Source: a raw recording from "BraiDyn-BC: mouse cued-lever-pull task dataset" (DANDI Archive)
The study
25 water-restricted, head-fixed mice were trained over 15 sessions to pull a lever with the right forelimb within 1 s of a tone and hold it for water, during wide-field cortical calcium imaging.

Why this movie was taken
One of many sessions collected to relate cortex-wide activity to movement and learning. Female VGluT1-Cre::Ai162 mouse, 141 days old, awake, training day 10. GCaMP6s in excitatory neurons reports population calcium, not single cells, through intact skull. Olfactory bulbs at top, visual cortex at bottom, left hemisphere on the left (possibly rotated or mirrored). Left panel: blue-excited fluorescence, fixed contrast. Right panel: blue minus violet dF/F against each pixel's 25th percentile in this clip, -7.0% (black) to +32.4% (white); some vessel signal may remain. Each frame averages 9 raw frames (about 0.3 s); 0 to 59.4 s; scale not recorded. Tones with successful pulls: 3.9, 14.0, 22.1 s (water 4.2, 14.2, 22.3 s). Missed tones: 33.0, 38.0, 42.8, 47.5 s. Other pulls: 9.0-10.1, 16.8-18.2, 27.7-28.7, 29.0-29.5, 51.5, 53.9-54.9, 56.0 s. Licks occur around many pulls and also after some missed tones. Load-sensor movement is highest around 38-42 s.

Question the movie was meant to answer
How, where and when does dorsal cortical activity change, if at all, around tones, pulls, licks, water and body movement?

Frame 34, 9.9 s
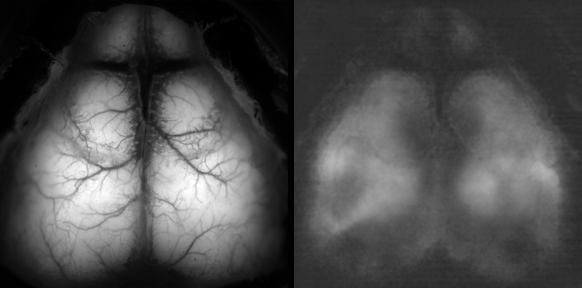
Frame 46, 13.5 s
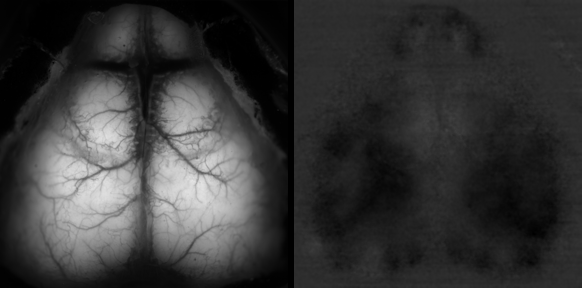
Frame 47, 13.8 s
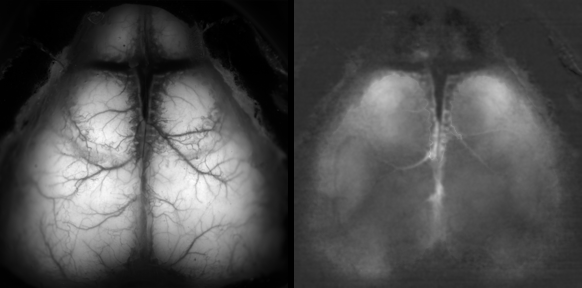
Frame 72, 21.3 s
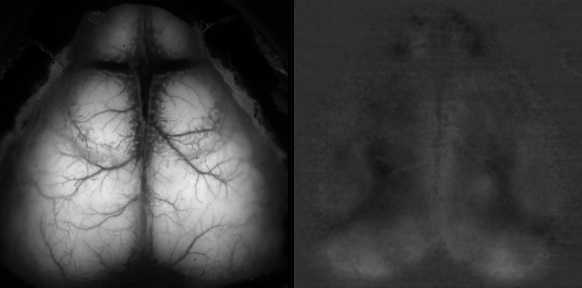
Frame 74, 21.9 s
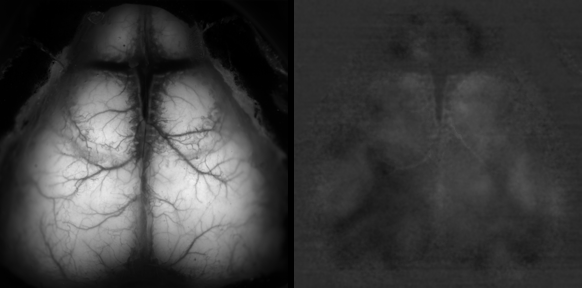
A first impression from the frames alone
Veins flash when the mouse starts a new lick bout, with or without tone, pull or water. Seen: the sinus and its tributaries become brighter than the surrounding cortex for about one to three averaged frames. By 39.0, 49.2 and 54.9 s most of this is gone while the cortical pattern persists. The notes place each flash within about half a second of a new lick bout. It is absent from the 45.9 s burst without licks, from the pulls without licks and from the opening movement burst. Established: vessels contain no GCaMP neurons, and haemoglobin absorbs the exciting light, so less venous blood would raise fluorescence. Inference: lick initiation or bracing briefly empties or displaces cortical veins, perhaps through jaw, neck or abdominal muscle contraction that raises intracranial or venous pressure. At 54.0 s the flash comes with nearly uniform cortical brightening, so part of the 'cortex-wide' rise could share this source. This could be a lick-locked hydraulic event in the head, distinct from ordinary neurovascular coupling.

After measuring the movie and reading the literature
Brain surface veins brighten around licking onset
In most new bursts of licking (31 of 40 in five one-minute clips from four mice), the large veins on top of the brain briefly brightened, probably because they held less blood, and two strong body movements without recorded licks did the same, so the blood-corrected movie still carries some blood signal at those moments.

What cannot be tested comes first. There is no pressure or muscle recording, no GFP control and no raw violet frame here, so the cause of the flash stays an inference.

The flash itself is real. In the main movie the sagittal sinus brightens 17 to 30 blue points more than nearby cortex at seven times between 14 and 54 s. Bridging veins and the posterior confluence join in. Image shift was at most 0.04 px and the sinus did not broaden. Small-vessel sharpness fell 2-4%, so some axial movement may contribute.

Could processing have produced it? Not the blue flash, which is in the undamped, unclipped panel; averaging nine raw frames only blurs its timing. But the difference panel is damped in dim pixels and clips in the sinus, which had inflated my first violet values. In undamped, unclipped midline pixels the violet excess is 5.5 to 10.5 points at the same seven bouts, and only 1-3 points in bright bridging veins. Since violet is insensitive to calcium, less blood in the veins remains the best account. Blue vein changes are 1.6-2.1 times violet ones, so plain subtraction leaves a bright residue.

Counts: blue rose above 5 points in 31 of 40 lick bouts in five one-minute clips from four mice, and in 8 of 10 bouts without a pull. The stricter violet test gives 28 of 40. Controls: 1 of 11 pulls without licks (main 51.5 s), 1 of 17 tones without lick or pull, 2 of 270 overlapping quiet windows. The lick-free rest movie gave none.

Against a lick-specific event: 9 of 40 bouts had no flash; 2 of 11 strong-movement bins without licks had one (other2 54-55 s, other3 28 s); in the main movie the rise starts up to 0.7 s before tongue contact; and in other3 and other5 every bout overlaps a pull. Licking onset is a frequent companion, not a proven cause. Bracing with raised pressure in the head would fit.

Nearest known work is PMC11931294: haemoglobin falls early in large draining veins when mice start to run, with pressure offered as a cause. PMC4181491 reports dural constriction in running. New here is the lick and lever setting and the leak into subtracted calcium maps. The passages found in the source paper do not mention it.

The 54.0 s cortex-wide rise is mostly not venous: violet rose 1.8 points against 16.1 corrected. At other onsets the leak beside the midline may reach 25-58%, a rough estimate that assumes cortex shares the veins' ratio.

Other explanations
1. Defocus or axial brain movement spilling cortical light over the sinus. For: sharpness of small vessels falls 2-4% (movie SD 1-3%); cannot be fully excluded. Against: half-depth width of sinus 18.2 to 17.6 px. About 0.15 as main cause.
2. Lateral motion or registration. Against: shifts at most 0.04 px. About 0.02.
3. Display processing (damping, clipping). It did inflate my first violet values. Against as full cause: the blue panel is neither clipped nor damped and flashes; violet excess remains in pixels where damping is negligible. About 0.03.
4. Cortical calcium light scattered over veins. For: cortex brightens too. Against: violet excess in undamped midline pixels; at 42.0 s whole-cortex corrected signal falls 5 points while veins flash. About 0.03.
5. Oxygenation change instead of volume: not separable with these wavelengths. About 0.02 alone; may contribute.

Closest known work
PMC11931294 (Eyre et al. 2025; passages opened). Same: early fall in haemoglobin in large veins draining to the sagittal sinus, and in meningeal veins, at movement onset in awake mice; pressure rise compressing veins offered as a cause. Different: treadmill running, thinned window, optical spectroscopy.
PMC4181491 (Gao and Drew 2014; abstract opened). Same: most dural vessels constrict during locomotion (-11.2%). Different: two-photon diameters, running.
PMC8285666 and PMC7332290: openings seen in search only, not opened.
Left as new: the event around lick bouts in a head-fixed lever task, over the whole midline sinus, and its leak into subtracted GCaMP maps.

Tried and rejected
- My own first violet numbers: inflated by damping and clipping; replaced.
- Lateral shift: at most 0.04 px. Broadening of sinus: none.
- Tone as sole trigger: 1/17 tones without lick or pull (other5 3.9 s, 6.1).
- Pull as sole trigger: 1/11 no-lick pulls (main 51.5 s, 5.9). The other3 pull at 27.5 s scored 3.0 in blue but 7.0 in the earlier violet trace, and a flash followed at 28.35 s.
- Strict lick specificity: rejected by other2 54-55 s (blue 9.3, undamped violet up to 3.1) and other3 28.35 s (blue 10.7, undamped violet 6.8). The other2 events equal or nearly equal that mouse's 41.2 s lick flash (10.9, 3.8).
- 54.0 s cortex-wide rise as mostly venous: whole-cortex violet +1.8 against corrected +16.1. Rough leak estimate beside the midline 6-15% at frames 181-182, 25-31% at frames 48, 75 and 129, 58% at frame 161; at frame 141 the estimate fails because corrected signal fell.
- A last literature search was refused.

